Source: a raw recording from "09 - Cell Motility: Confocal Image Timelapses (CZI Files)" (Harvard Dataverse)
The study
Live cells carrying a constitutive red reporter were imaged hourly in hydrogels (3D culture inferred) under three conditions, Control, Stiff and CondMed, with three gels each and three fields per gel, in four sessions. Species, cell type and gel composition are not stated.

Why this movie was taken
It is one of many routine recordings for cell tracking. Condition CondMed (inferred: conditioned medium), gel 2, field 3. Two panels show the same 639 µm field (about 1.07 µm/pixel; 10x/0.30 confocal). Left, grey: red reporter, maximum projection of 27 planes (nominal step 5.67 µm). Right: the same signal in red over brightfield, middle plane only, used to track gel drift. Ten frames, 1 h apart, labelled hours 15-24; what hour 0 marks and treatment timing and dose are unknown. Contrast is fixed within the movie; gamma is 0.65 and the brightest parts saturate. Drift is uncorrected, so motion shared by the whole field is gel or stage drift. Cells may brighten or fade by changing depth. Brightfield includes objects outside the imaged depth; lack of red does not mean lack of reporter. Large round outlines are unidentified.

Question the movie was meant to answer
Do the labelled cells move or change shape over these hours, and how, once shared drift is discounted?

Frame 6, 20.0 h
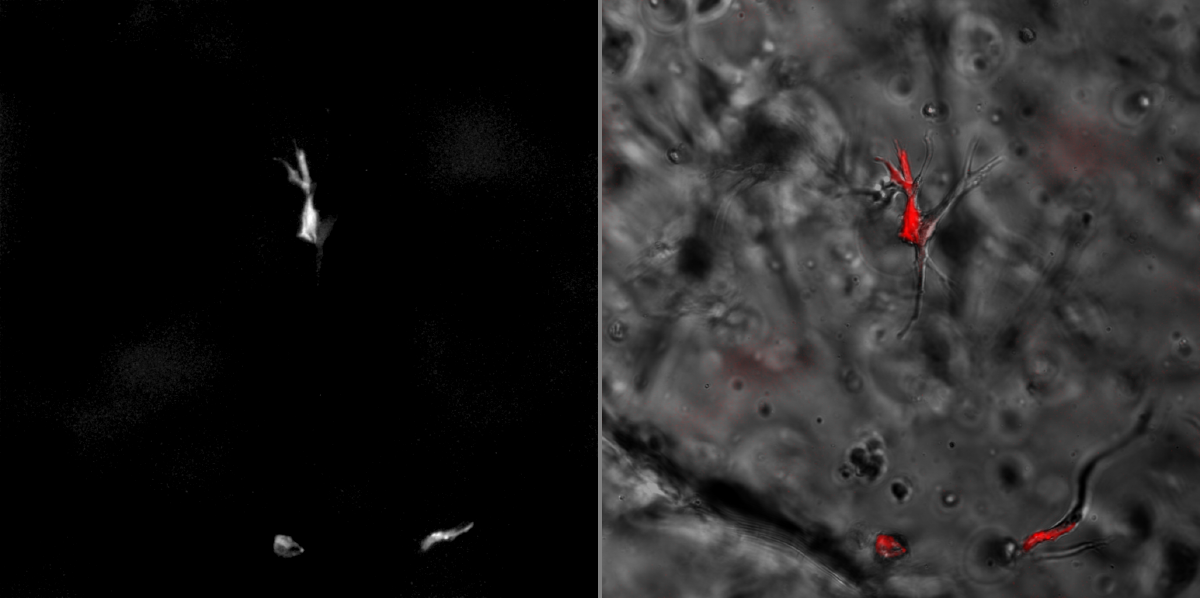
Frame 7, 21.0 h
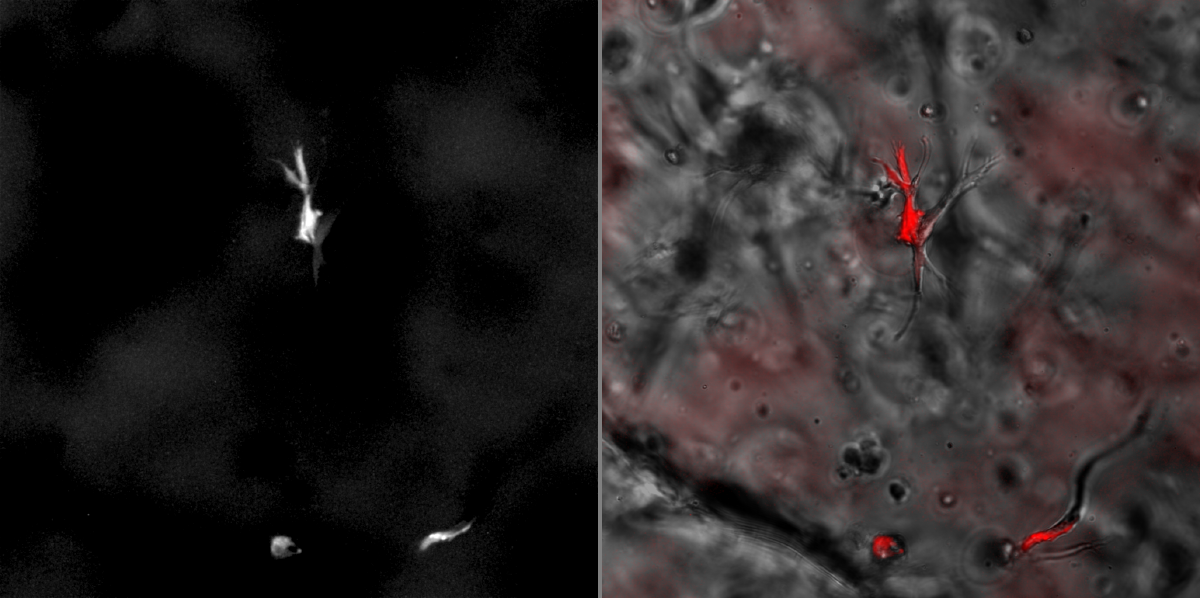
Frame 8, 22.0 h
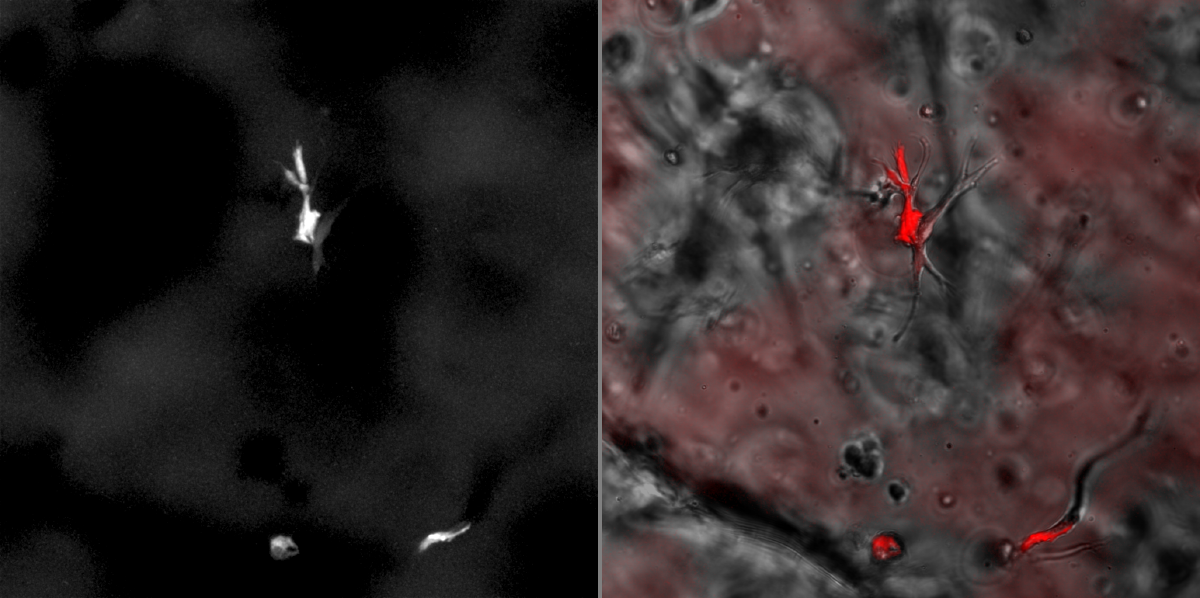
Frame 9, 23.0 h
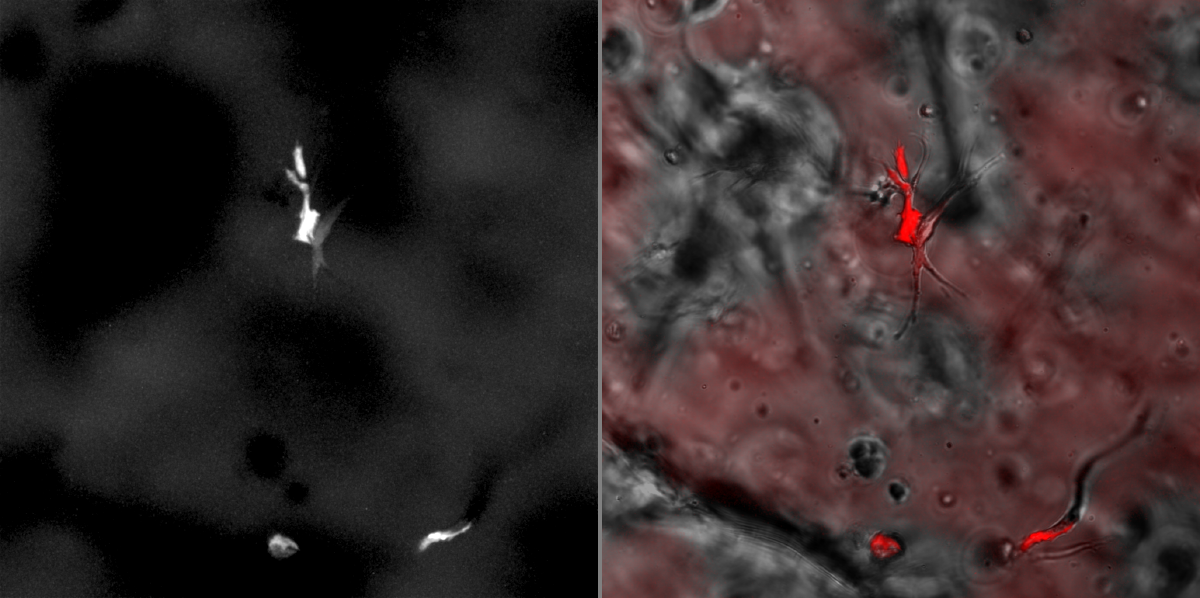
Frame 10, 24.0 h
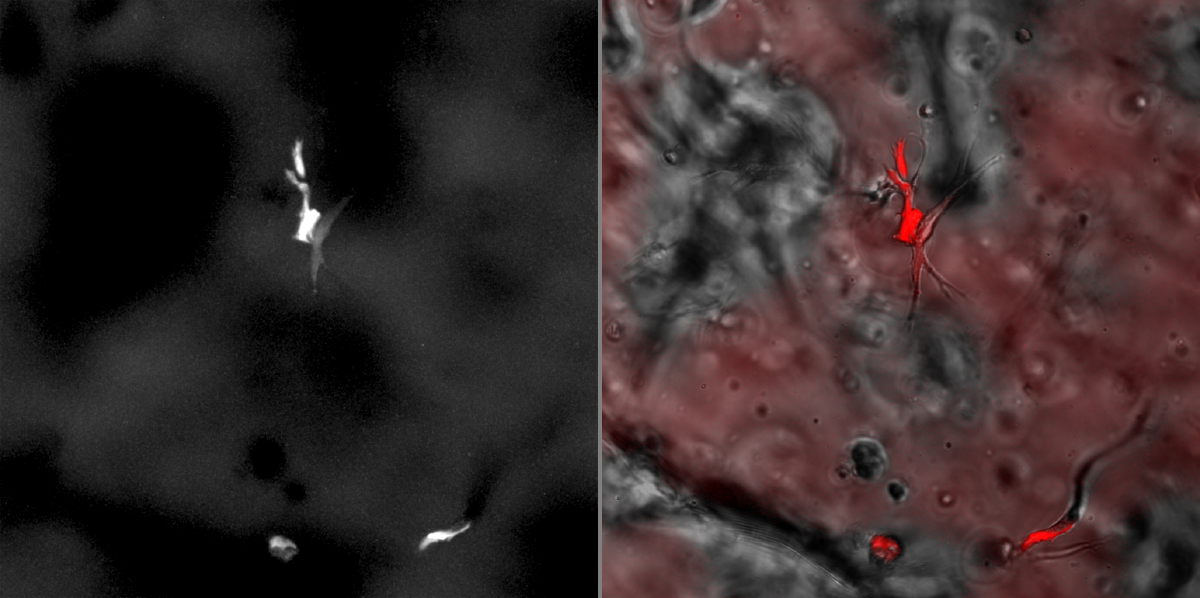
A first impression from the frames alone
A stationary unlabelled or out-of-depth body suddenly relocates beside cells that stay anchored. Seen: a large dark blurred body stays beside the pair for hours, looks paler and more drawn out around 21-22 h, then lies about 45-50 µm away at 23 h and about 20 µm further at 24 h along the same line. Gel drift is only 1-2 µm and the labelled bodies hold. Established: cells in 3D matrices can hold still, then release the rear and translocate along a leading process. Inference: this is a cell making a burst move, so the gel permits migration and the labelled subset may not represent motility in the field. Alternatives are one body fading while another comes into view, or a large change in depth.

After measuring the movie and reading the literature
A blurred cell holds still, then moves away
In one movie, one blurred body, probably a cell, stayed within about 8 micrometres per hour for seven hours, then lost its trailing arm and shifted about 44 micrometres in one hour and 19 in the next along the line of its opposite arm; what drove the move was not tested.

What cannot be tested comes first: with one brightfield plane, one frame per hour and no nuclear or membrane marker, neither depth, identity nor speed within the hour can be settled. The event is one body in one movie.

It is nevertheless there. Beside two branched cells that hold their place, a blurred dark body wanders by at most 8 um per hour until 22 h. It becomes paler and longer, with a trailing arm that darkens over several hours. At 23 h that arm is gone and the body lies 44 um away; at 24 h it is 19 um further along the same line. The old seat empties and the new seat fills in one interval, while static blobs of similar blur barely change. The old seat also clears in the red haze, though the haze says nothing about the new seat. Drift is far too small. One cell translocating is the best reading, about 0.8.

The cause is open. Texture behind the lost tail shifted rearward by up to 1.3 um in that interval and not in others, as release of a tail under tension would predict. But texture nearer the old seat did not shift, the patch holds another blurred body that brightened at the same time, and I chose it after seeing an odd tile. Two further results sit awkwardly with a simple pull from the front: the upper arm was fading before the move, and the body shifted about 7 um the other way just before it. Tension release is about 0.4; gel recoil about 0.35.

Of 27 tracked dark bodies in six movies, this one alone stepped over 30 um. That count is a lower bound: the tracker loses long jumps, and Control gel 1 field 2 has an unresolved 60 um loss-and-gain pair. That movie also shows two shuttling bodies and a labelled cell whose stretched end retracts between 21 and 22 h, so mobile dark bodies and sudden retraction are not limited to this condition.

The behaviour is known. Slingshot migration (PMC6414652) and the ordinary translocate-and-release cycle in PEG hydrogel (PMC3857815) would each cover it. The record reports nothing of the kind and no source paper was found. Whether labelled cells misrepresent motility stays untested, since this cell may carry reporter outside the imaged depth. All brightfield planes, if saved, and frames every few minutes would decide.

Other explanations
1. Two static objects exchanging focus (about 0.07). Against: neighbours keep their look, the old seat also clears in the haze, and 24 h would need a third object.
2. Mainly a change in depth (about 0.1). For: area and integrated darkness are larger after the move (858-861 against 744-787 on most early frames). Only other planes could decide.
3. Gel or stage drift (below 0.01). Within 130 px, tiles moved by a median of 0.14-0.18 px in that interval, with maxima of 1.7-2.1 px, against about 40 px for the body.
4. Smooth crawling within the hour instead of a snap (about 0.6 given translocation). Hourly frames cannot separate them.
5. The rearward shift is a neighbouring body changing shape, or an optical effect of the dark body leaving the light path (together about 0.65, against 0.35 for gel recoil). For: the patch contains a blurred body that brightened in the same interval; tiles nearer the seat do not shift. Against: fine texture, locally normalised, in one interval only.
6. Rounding for division or death (about 0.05): no daughters or fragments by 24 h.

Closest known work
PMC6414652 (passages opened) is nearest: slingshot migration of fibroblasts in deformable synthetic fibre matrices. Same: a long stagnant phase, loss of the trailing attachment, then a large step; mean recoil 58.7 +/- 21.3 um against a 44 um hourly step here. Differs: fibres, stretch and recoil were seen directly, in 25 cells; here there is one body, hourly, gel unstated.
PMC3857815 (passages opened): human dermal fibroblasts in degradable PEG hydrogel cycle through elongation, attachment, body translocation and rear release. Same cycle in a synthetic gel; the passages read do not describe gel recoil. This ordinary cycle would also fit the present event.
PMC9395190 (passages opened): 3T3 cells in cell-derived matrix with matrix displacement maps; no long hold then jump in the passages read.
PMC6863396 (abstract only): rear retraction in 3D matrix under membrane-tension control.
Left as new: only another example, in this dataset.

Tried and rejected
Drift and regional stretch: rejected as the cause. Focus change: disfavoured by stable blobs and the haze, not excluded. Recoil of in-focus features: in 22->23 h beads, branches and clumps moved up to about 0.5 px (right branch 0.49, lower clump 0.53), similar to other intervals; the right branch moved about 1.0 px in 23->24 h, when the dark body overlapped it.

Recoil of texture: the patch was chosen after seeing an unusual tile. It ranks first of 2,262 patch-intervals (0.92 um), but these overlap heavily, the list keeps coherent patches only, and other patches reach 0.74 um (18 h) and 0.70 um (22 h, about 250 um away). A nearby tile moved 2.4 px in the interval before.

Forward recoil ahead: not readable, as the process itself moves there.

Projection, averaging, excerpting: brightfield is one middle plane, not a projection, so projection did not create the move, but a single plane cannot show depth. The haze is a maximum projection clipped at zero, and it brightens across the field from 21 h. Red overlay may slightly alter the green values used for brightfield. Hourly sampling could make a crawl look like a jump.

